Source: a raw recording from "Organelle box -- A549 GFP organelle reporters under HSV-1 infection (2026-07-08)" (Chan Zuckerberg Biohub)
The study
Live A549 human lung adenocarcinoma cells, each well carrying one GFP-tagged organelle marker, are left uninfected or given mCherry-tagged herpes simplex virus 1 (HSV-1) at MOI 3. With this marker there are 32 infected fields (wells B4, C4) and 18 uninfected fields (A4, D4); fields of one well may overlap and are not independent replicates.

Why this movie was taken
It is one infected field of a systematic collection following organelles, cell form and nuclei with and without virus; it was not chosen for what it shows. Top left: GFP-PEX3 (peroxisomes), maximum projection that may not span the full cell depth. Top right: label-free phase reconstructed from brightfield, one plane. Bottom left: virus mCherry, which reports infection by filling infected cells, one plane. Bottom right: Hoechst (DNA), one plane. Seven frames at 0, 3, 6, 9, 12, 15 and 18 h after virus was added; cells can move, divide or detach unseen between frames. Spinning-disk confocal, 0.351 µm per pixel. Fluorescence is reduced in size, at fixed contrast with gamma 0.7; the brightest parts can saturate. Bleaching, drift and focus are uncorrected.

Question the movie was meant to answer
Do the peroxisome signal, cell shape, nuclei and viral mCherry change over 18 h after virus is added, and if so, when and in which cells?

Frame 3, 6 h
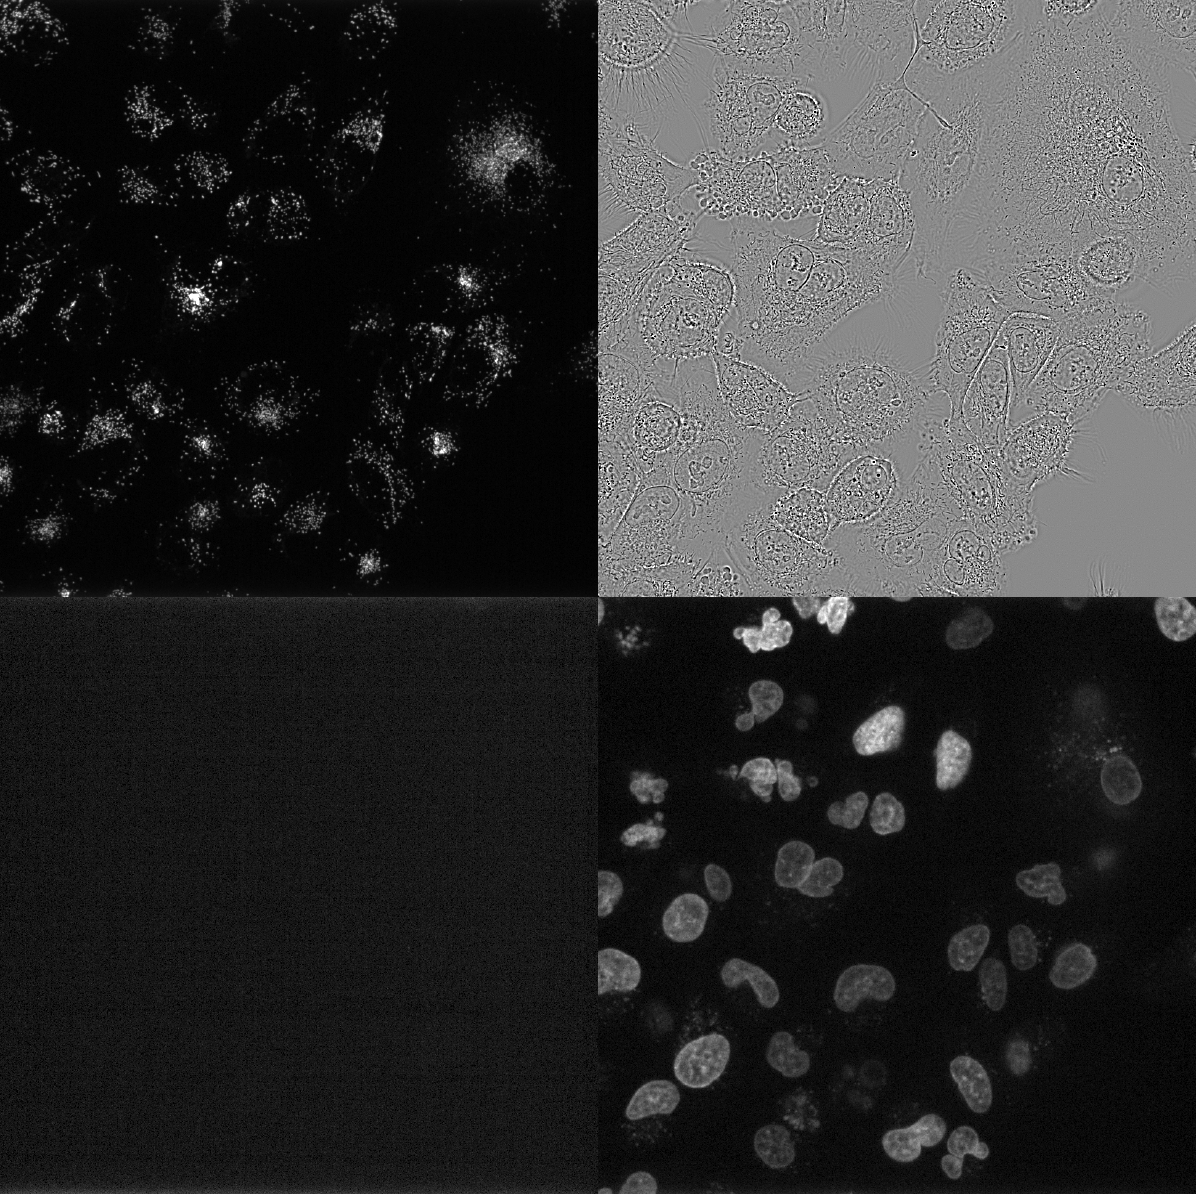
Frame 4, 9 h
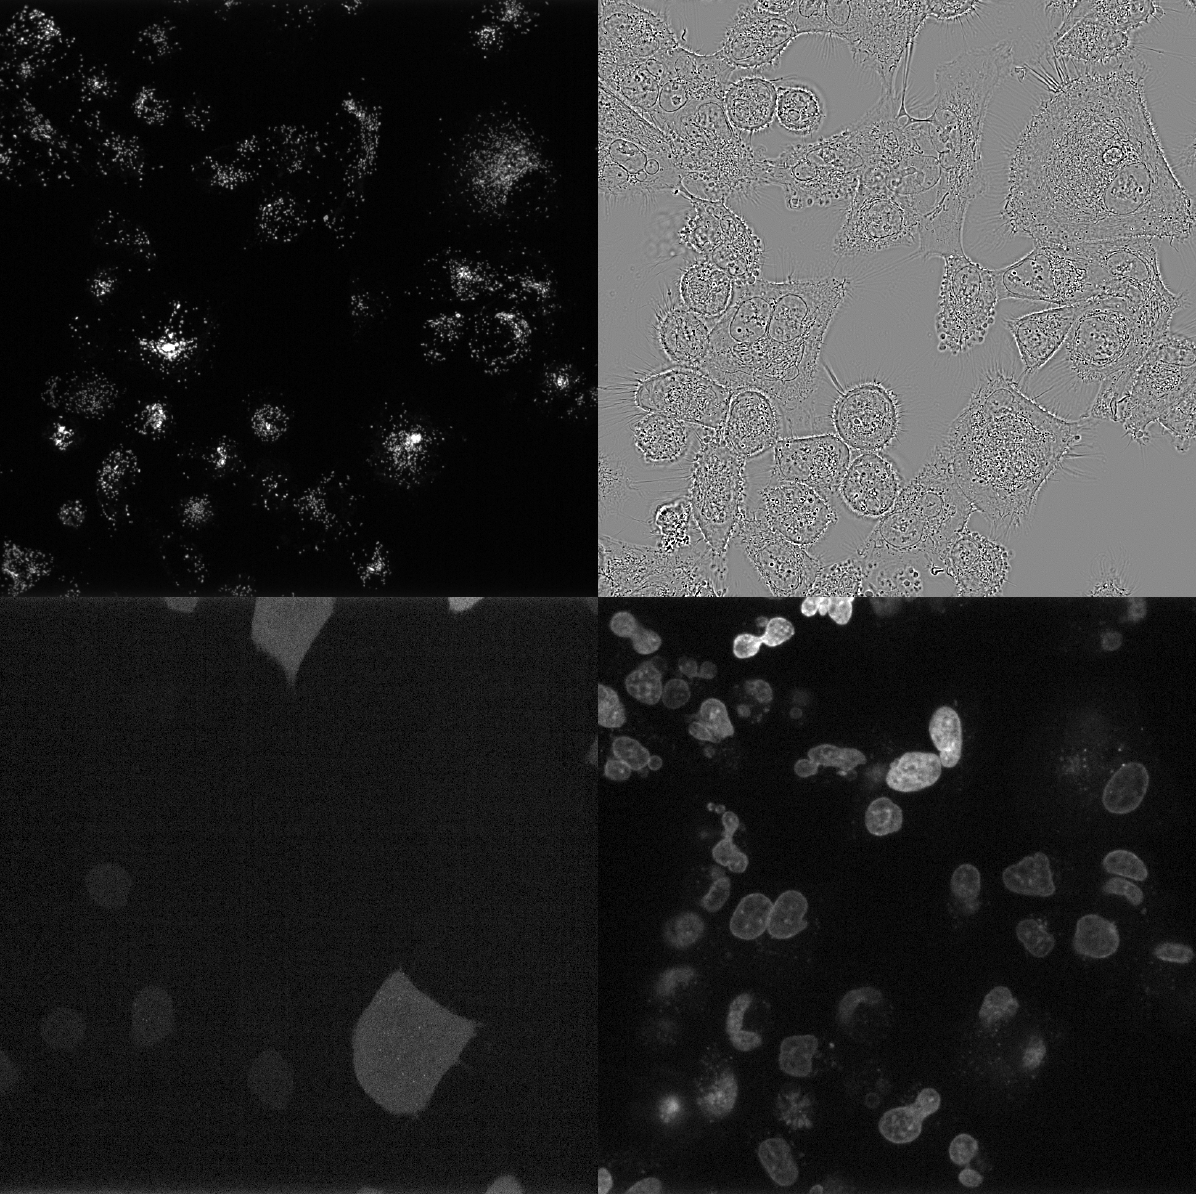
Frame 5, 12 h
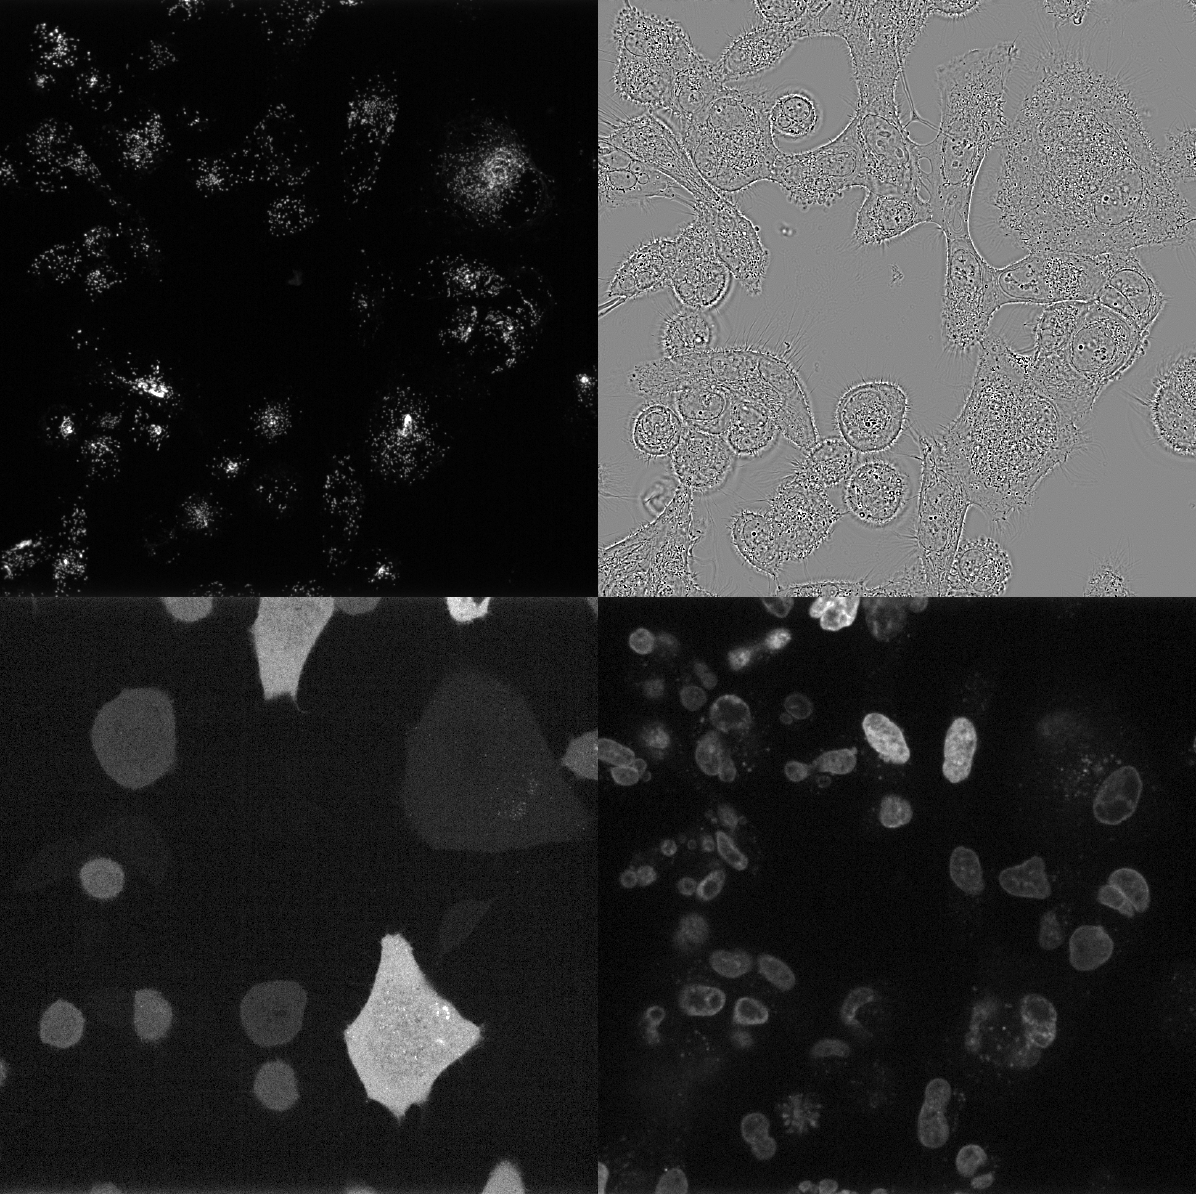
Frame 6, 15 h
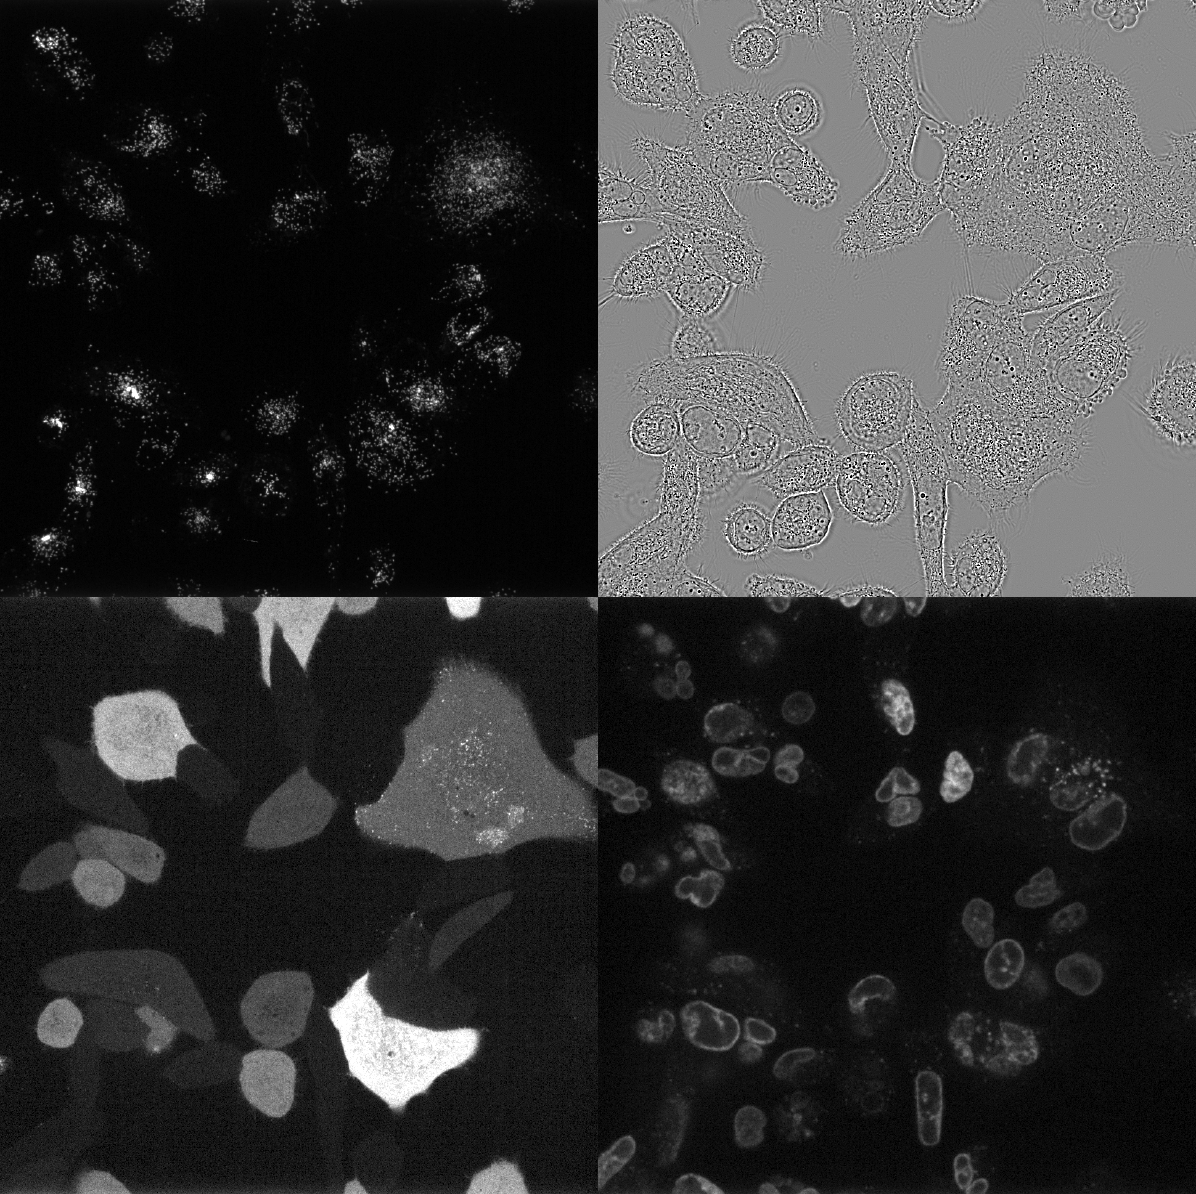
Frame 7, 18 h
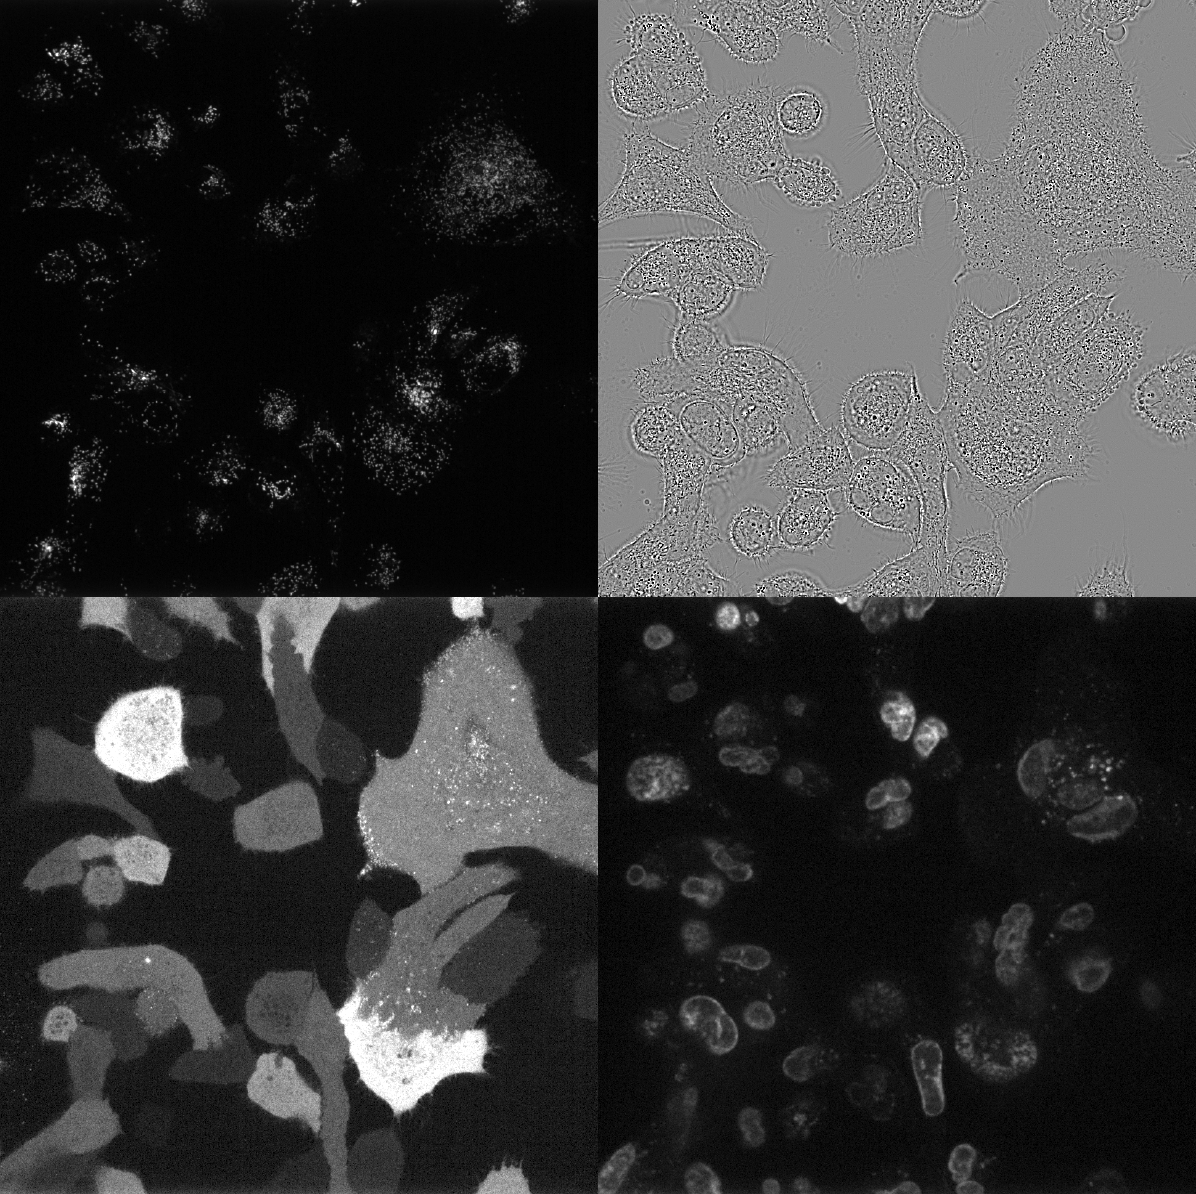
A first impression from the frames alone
Neighbours probably fuse with one another but not with the strongest expresser they touch. At 15 h these neighbours carry different weak mCherry levels with visible steps. By 18 h several share one even level with no internal step and nuclei stacked inside, yet a sharp step remains at the leader and at dimmer cells beside them. Fusion would be expected to involve the cell making most viral protein, so selective merging among weaker cells is odd. It suggests that reporter level alone does not set fusion competence, or that the leader's surface is already refractory. Overlap in one plane or a chance match of levels are alternatives.

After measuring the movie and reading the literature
Three dim infected cells seem to merge
In one of four infected movies, three neighbouring lung cells with different weak viral-reporter levels came to share one even level with no visible border between 15 and 18 hours, as if they had fused, while the one much brighter cell they touch was still separate at 18 hours.

The tests that would prove fusion, a membrane marker, reporter exchange after bleaching, z-stacks and short intervals, cannot be run here. What follows rests on one group of three cells in one of four infected movies.

HSV-1 puts fusion glycoproteins on infected cells, and some strains make cells merge into syncytia (reviewed in PMC8472851). Did three weakly labelled neighbours merge while the bright cell they touch did not?

The observation holds. At 15 h the upper, middle and slender cells stood at about 15, 31-38 and 54 units with visible steps. At 18 h they read 232-255, and ten patches vary by 3.0%, no more than within the arm or slender part alone. The leader's border remains abrupt, about 250-290 to 850-930, and the flanking dim cells read 75-86. Two of 100 touching pairs match within 5%, an underestimate because segmentation misses equal pairs. A lobed nucleus now abuts another; the slender cell's nucleus stays apart.

Fusion is the best explanation, about 70%, inferred. Against it: the group was chosen after the fact, two unconnected dim cells also match at about 77, a dark gap persists along part of the slender cell, and one plane can miss a boundary. Projection is not the cause, since mCherry is a single slice.

That the leader is separate at 18 h is seen, in one of one contact. It argues against an open bridge at that moment. Why it is separate is untested; neither a refractory surface nor independence from reporter level follows.

The group brightened strongly (+195 to +236) while the leader stopped rising and its thresholded total fell. I do not read this as transfer: a U-shaped cell (about 51 to 263-295), an elongated cell (26 to 192-210) and one at 66 (+217) rose comparably without signs of fusion, bright cells often plateau, and the gradient toward the leader resembles its halo.

In C_4_13 nuclei gather into a chain inside one evenly filled cell by 15-18 h, and B_4_3 is suggestive, so fusion is plausible elsewhere. The specific pattern was not found again in three infected movies. Uninfected cells also show paired nuclei.

The record has no paper and does not mention fusion. Partial fusion with gathered nuclei is known for HSV-1 isolates (PMC10675736). I found no paper relating reporter level to which infected neighbours fuse, but the search was limited. Short-interval z-stacks with a membrane marker over many bright-dim contacts would decide it.

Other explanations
1. Chance match in packed cells (about 15%). For: dim cells rise about 1.3- to 17-fold in 3 h; two unconnected cells match at about 77; the group was picked because it is even, among about 100 pairs. Against: two contacting matches with no border.
2. Overlap, or one cell spreading into the place of another between frames (about 15%). For: A549 cells pile up, cells move unseen for 3 h, the leader border is jagged. Against: overlap in one slice does not equalise three cells, and the three shapes can still be recognised.
3. Leader briefly or partly connected to the group (about 10%; compatible with fusion, so not additive). For: the group gained about 2.9 M integrated units while the leader's thresholded total fell from 8.07 to 7.33 M; gains of +236, +213, +195 exceed those of the other automatically linked cells with 15-h level 8-60 (next +184). Against: that ranking is fragile. A cell at 66 gained +217, the U-shaped cell in this field went from about 51 to 263-295, and the elongated cell from 26 to 192-210, with no sign that they fused. The rise toward the leader (287 at 3-6 px, 248 beyond 30) was present at 15 h (85 to about 30) and the halo over empty background is 49 to 6. Bright cells often plateau, and the leader is partly saturated.
4. Leader refractory through receptor loss: untestable here, n = 1.
5. Display or processing: mCherry is a single slice, so projection cannot make it; no averaging across cells or time was used beyond smoothing and patch medians; contrast is fixed; 8-bit steps are about 4 units at this level, too small to hide the 15-h steps. Saturation affects only the leader. Single-plane sampling could hide a boundary tilted or lying above or below the plane.

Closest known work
Nearest: PMC10675736 (opened). HSV-1 isolates differ in syncytium formation: HB94 fuses strongly with nuclei gathered in one plane; HN19 shows 'only a small portion of membrane fusion'. Same: partial fusion, gathered nuclei. Differs: Vero syncytium assay fixed at 24 h, MOI 0.01, no per-cell reporter level. Left as new: only the description that three unequal dim cells converge while one bright contact stays separate.
PMC8472851 (opened): review of glycoproteins in virus-induced cell-to-cell fusion; the passages read do not address which infected neighbours fuse.
PMC12724350 (opened): HSV-1 glycoprotein fusion assay between effector and receptor-bearing target cells; its large syncytia images use VSV-G. Differs: transfected cells, not unequal infected neighbours.
PMC10374626 (opened): heterogeneous HSV-1 protein levels between cells; no fusion in the passages read.
PMC6570482, PMC10901367 (not opened): single-cell HSV-1 heterogeneity.
Loss of surface nectin-1 in gD-expressing cells is recalled from memory; searches did not bring up a paper testing it.

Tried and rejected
- Leak from the leader as shown by a gradient: a similar halo exists at 15 h and over empty background; not supported.
- Unusual brightening as evidence of an outside source: weakened by the U-shaped and elongated cells and the cell at 66.
- Automatic search for other converging groups: candidates viewed in C_4_13, B_4_13, B_4_3 and the round/elongated pair here kept internal steps, reflected movement, or were already one level; that last pair reads 112-151 against 192-210. Not every automatic candidate was viewed.
- Nuclear stacking as proof on its own: uninfected A_4_3 also shows touching paired nuclei.
- A check failed and was replaced by; a check returned nothing because searches had run out.

